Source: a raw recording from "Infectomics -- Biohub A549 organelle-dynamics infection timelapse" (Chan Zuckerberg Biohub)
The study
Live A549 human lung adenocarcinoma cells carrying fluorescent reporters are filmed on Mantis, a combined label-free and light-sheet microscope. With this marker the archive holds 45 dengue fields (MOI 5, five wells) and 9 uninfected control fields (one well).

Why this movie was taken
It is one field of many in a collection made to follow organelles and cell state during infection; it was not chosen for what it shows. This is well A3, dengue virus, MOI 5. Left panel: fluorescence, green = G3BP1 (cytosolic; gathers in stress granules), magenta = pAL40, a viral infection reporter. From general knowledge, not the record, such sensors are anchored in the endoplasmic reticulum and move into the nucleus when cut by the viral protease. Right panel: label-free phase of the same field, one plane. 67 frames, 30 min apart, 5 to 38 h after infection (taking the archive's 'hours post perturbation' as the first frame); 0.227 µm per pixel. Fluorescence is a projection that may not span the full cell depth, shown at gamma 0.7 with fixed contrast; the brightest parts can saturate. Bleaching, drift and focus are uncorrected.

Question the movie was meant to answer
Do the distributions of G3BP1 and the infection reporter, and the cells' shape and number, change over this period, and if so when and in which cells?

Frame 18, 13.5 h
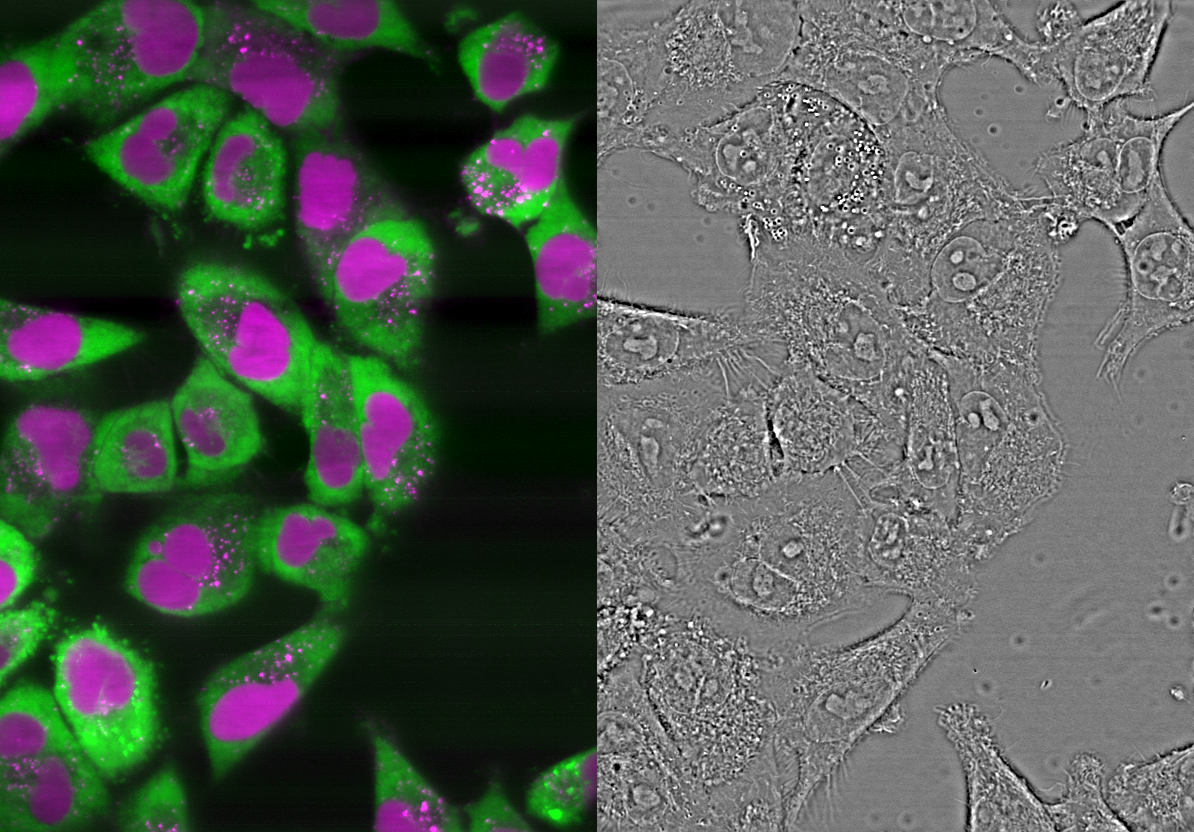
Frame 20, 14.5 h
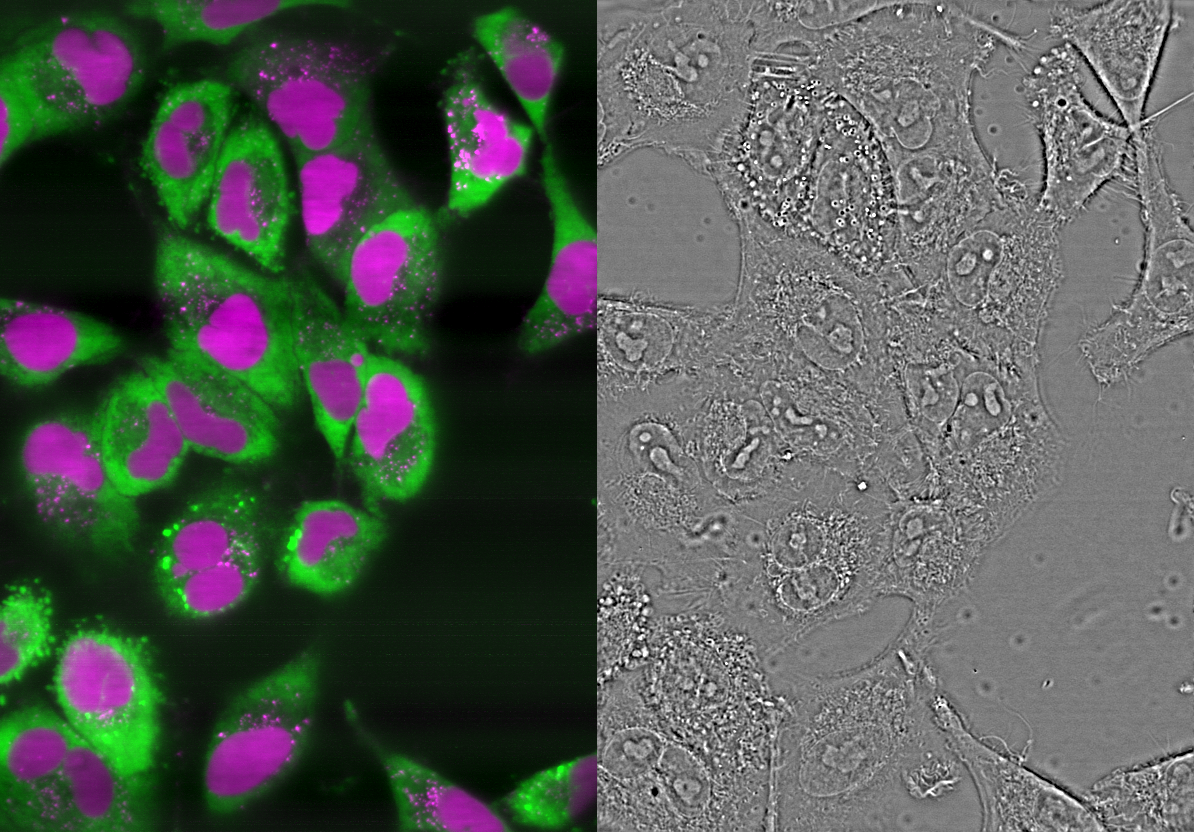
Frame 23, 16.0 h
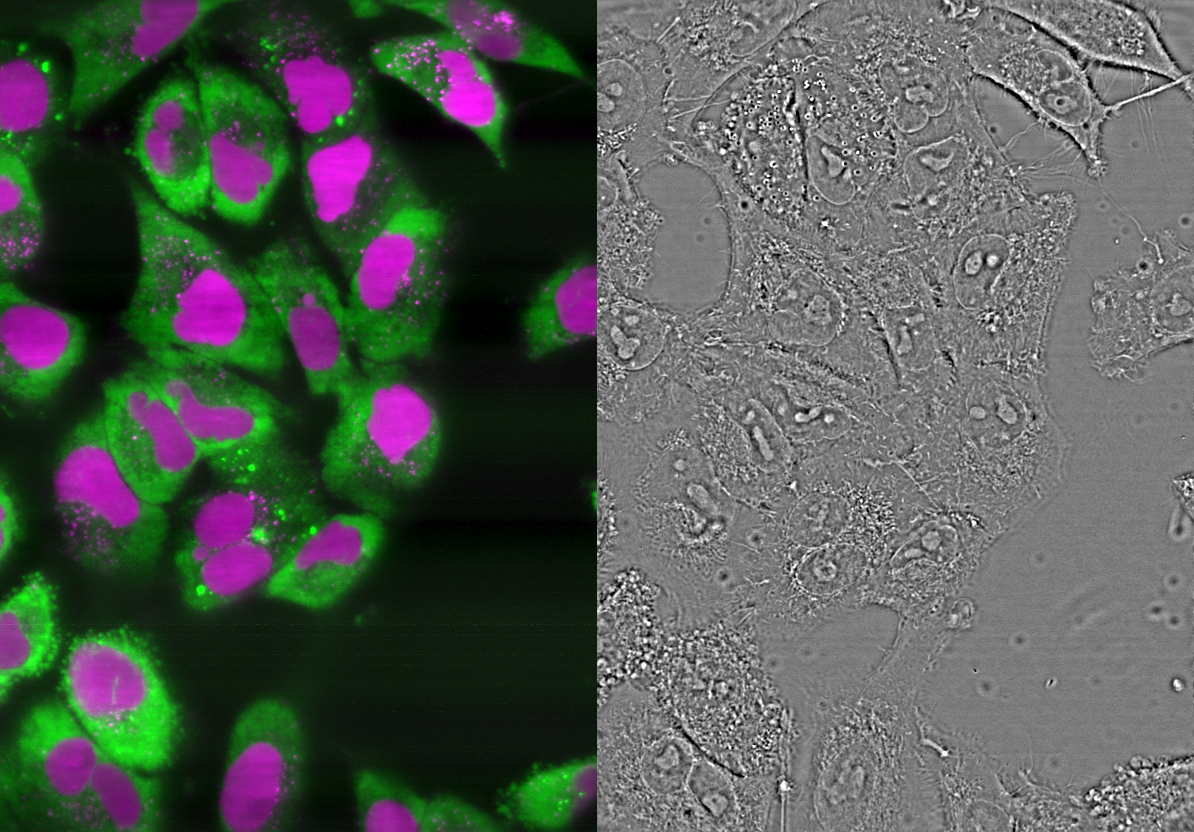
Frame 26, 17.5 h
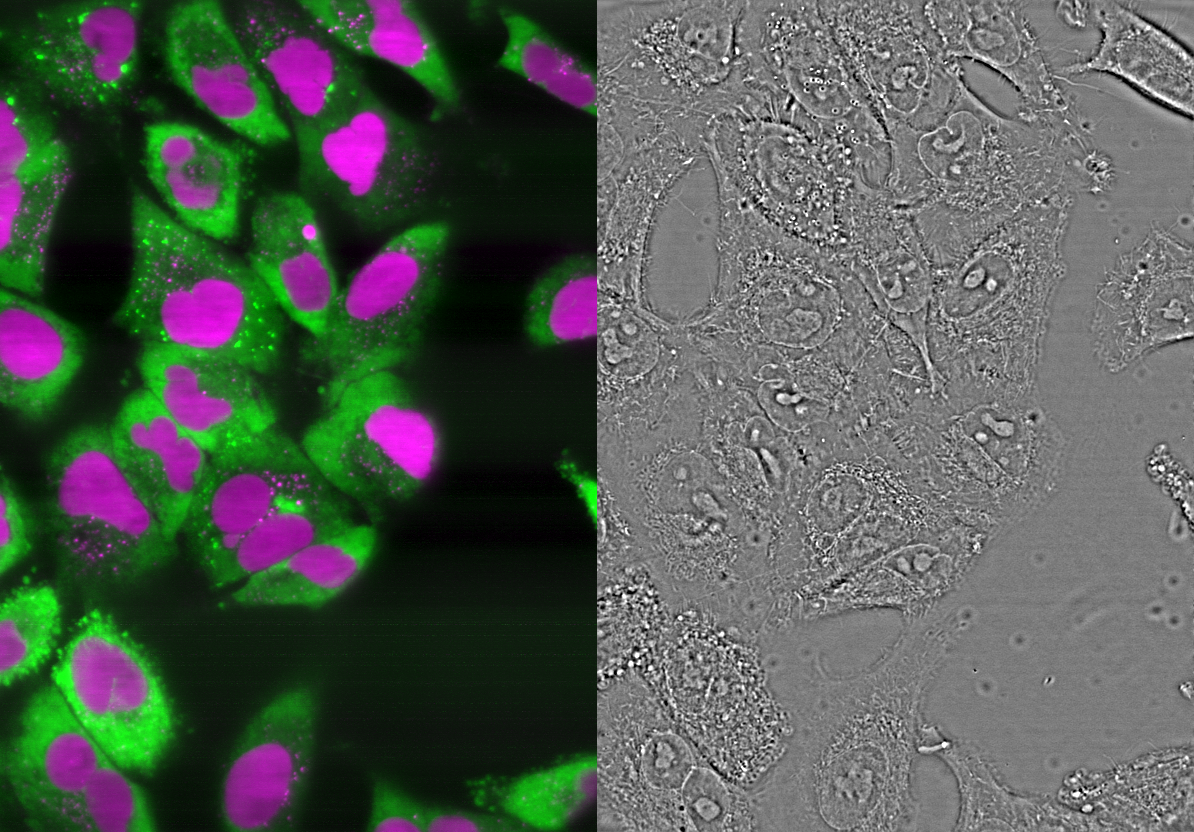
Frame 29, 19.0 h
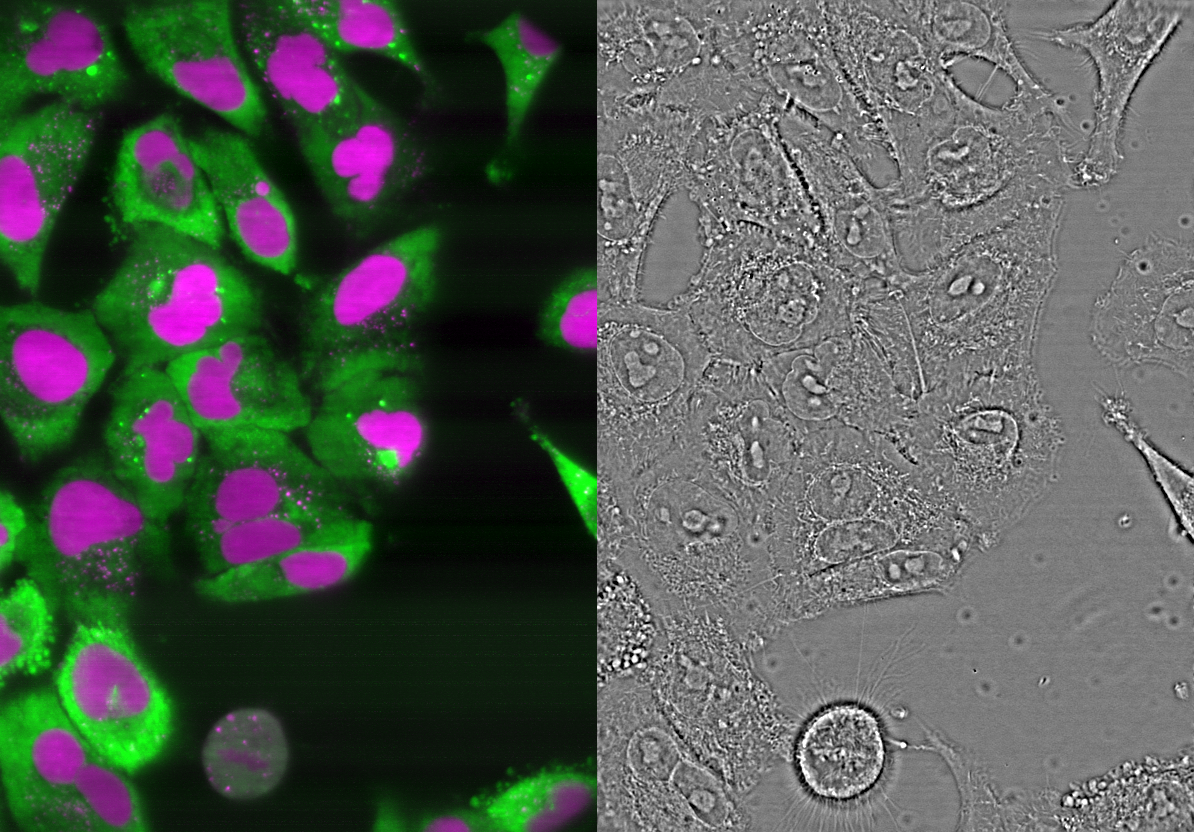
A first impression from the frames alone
Sisters of one reporter-positive mother take opposite fates, and the granule-rich sister survives. Seen: the central cell, reporter-positive before mitosis, yields two daughters by 13.5 h that stay in contact and can be followed by position. Both refill their nuclei with pAL40 to similar levels. By 26.0 h the lower sister is packed with large G3BP1 foci, while the upper keeps only a tight perinuclear cluster. The upper sister contracts and fragments at 31.0 to 32.0 h. The lower loses most scattered foci, keeps a mass in its nuclear notch and is intact at 38.0 h. The notes describe both cells but do not link them as sisters. Inference: two cells sharing mother, birth time, neighbourhood and probably inherited virus still diverge, so fate may depend on unequal inheritance or on the stress response itself. A strong granule response may delay death, though one pair cannot show that.

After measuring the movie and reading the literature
Infected sister cells diverge; granules do not explain it
Two daughters of one dengue-infected lung cell part ways, one dying and one still alive when filming stops, but the dying one formed stress-granule-like spots first, and in none of eight other sister pairs did a clearly spot-richer sister outlive a spot-poorer one.

The claim that granules protect a sister needs three tests: the order of events within the pair, other pairs, and a perturbation. The first two came out against it; the third cannot be run here.

A cell in the middle of the island already carries the cleaved reporter in its nucleus when it divides at 13.0-13.5 h. Its daughters can be followed in every frame, with no swap or intruder. The upper one contracts at 31.0 h and is debris by 32 h; the lower is attached at 38 h, when the film stops. That part stands.

The granule part depends on when one looks. The daughter that dies forms G3BP1 foci first: ten at 23.0 h, none in its sister. The sister's burst comes at 26.0 h (1067 against 306 px) and leads to 29.5 h. In the last hour the doomed cell leads again (525 against 386 px).

Eight other pairs were followed by eye in five dengue fields. With the index, 5 of 9 end with one sister lost and one intact, one more loses both about 8 h apart, and 3 keep both. In none of the eight did a clearly granule-richer sister outlive a poorer one. I then measured four of them, after checking that the measure recovers the index burst. In one A2 pair the first to die had more foci (112-130 against 0-8 px); in another it had more at first (240-347 against 19-43 px) but less later, a result that runs against a simple harmful reading too. B2 showed a weak excess in the dying cell, and B1 was mixed. The contracted cell of the second A2 pair partly respread, so its death is unsure.

Reporter level does not rescue the idea. The doomed index sister was brighter at 22.5-24 h, but across five measured pairs the first to die was brighter in two and dimmer in two, with one mixed.

Could the imaging create this? Loss of a cell is seen directly. Focus counts are more fragile: the projection may miss cell depth, rounding cells thicken and sharpen texture, and 30 min sampling hides short episodes. Such effects could alter single granule values, though not the absence of foci in the flat lower sister at 23 h followed by its burst at 26 h.

Seen: lineage, fate, order of foci. Untested: cause. Scatter in death time suffices, as known for other death stimuli (abstracts). The nearest paper opened follows A549 sisters under a toxin; dengue is reported to suppress stress granules. What is left is a description of uncoupled sisters, not a rule.

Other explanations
1) A strong granule response delays death (first reader; about 5%). For: L's burst at 26 h and its presence at 38 h (1 pair); late frames 48-57 of the A2 born-28 pair, where the intact sister scores higher. Against: U had foci 3 h earlier and carried them 8 h; in A2 born 16, A2 born 28 (frames 38-44) and weakly B2 born 27 the first-dying sister had more; B1 born 20 is mixed. 
2) Foci or perinuclear G3BP1 masses precede death (about 15%). For: the same three pairs and U's renewed foci. Against: L carries a mass to 38 h; the main born-16 lower sister and B2 and B3 cells had foci and live; A2 born 28 has the order reversed late. 
3) Unequal infection progress decides fate (about 20% as a contributor, compatible with the best explanation). For: higher pAL40 in the dying sister in the index pair and A2 born 16. Against: lower in A2 born 28 and B2 born 27, and late in B1 born 20; the signal reports cumulative cleavage and expression, not virus load. 
4) Contact with the earlier corpse (about 20.5-25 h) harmed U: not excluded (about 10%). 
5) Tracking swap: below 3%.

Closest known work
Nearest opened: PMC6039982 (passages read): A549 cells tracked under a toxin; sister cells tend to die by similar modality. Same cell line and lineage logic; toxin not virus, and death modality not granule load. PMC5225315 (passages read): dengue and Zika repress host translation and suppress stress granules and eIF2alpha phosphorylation; same virus and pathway, no sister-cell fate in the passages read; here transient G3BP1 foci occur in reporter-positive cells. Not opened, abstracts only: PMC10653888 (PKR-dependent eIF2alpha phosphorylation peaks at 24 h in dengue and Zika), PMC4461398 and PMC5785974 (fractional killing from cell-to-cell variability), PMC11649789 (stress granules protect after lysosomal damage), PMC6613768 (Zika and stress granule proteins). Left as new: only the descriptive fact that dengue-infected A549 sisters can differ in G3BP1 timing and fate; no rule.

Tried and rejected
Automatic territories for granules: failed, replaced by hand boundaries. Granule-rich sister survives: not supported in 0 of 8 other pairs, four of them measured. Higher reporter predicts death: 2 of 5 pairs only. Swap, repeated frames, saturation: not found. The disc masks of a check cut through cells and include some texture; a larger top-hat (radius 14) was dominated by cell edges and not used. In B1 born 15 neither sister had notable granules by eye; it was not measured. Sister versus random-neighbour comparison, blinded scoring and all 45 fields: not run. Some mitoses (B1 frame 11, A2 frame 12, B2 frame 45, B3 frames 15 and 18, main frame 29) were not followed; the pair list is a convenience sample.

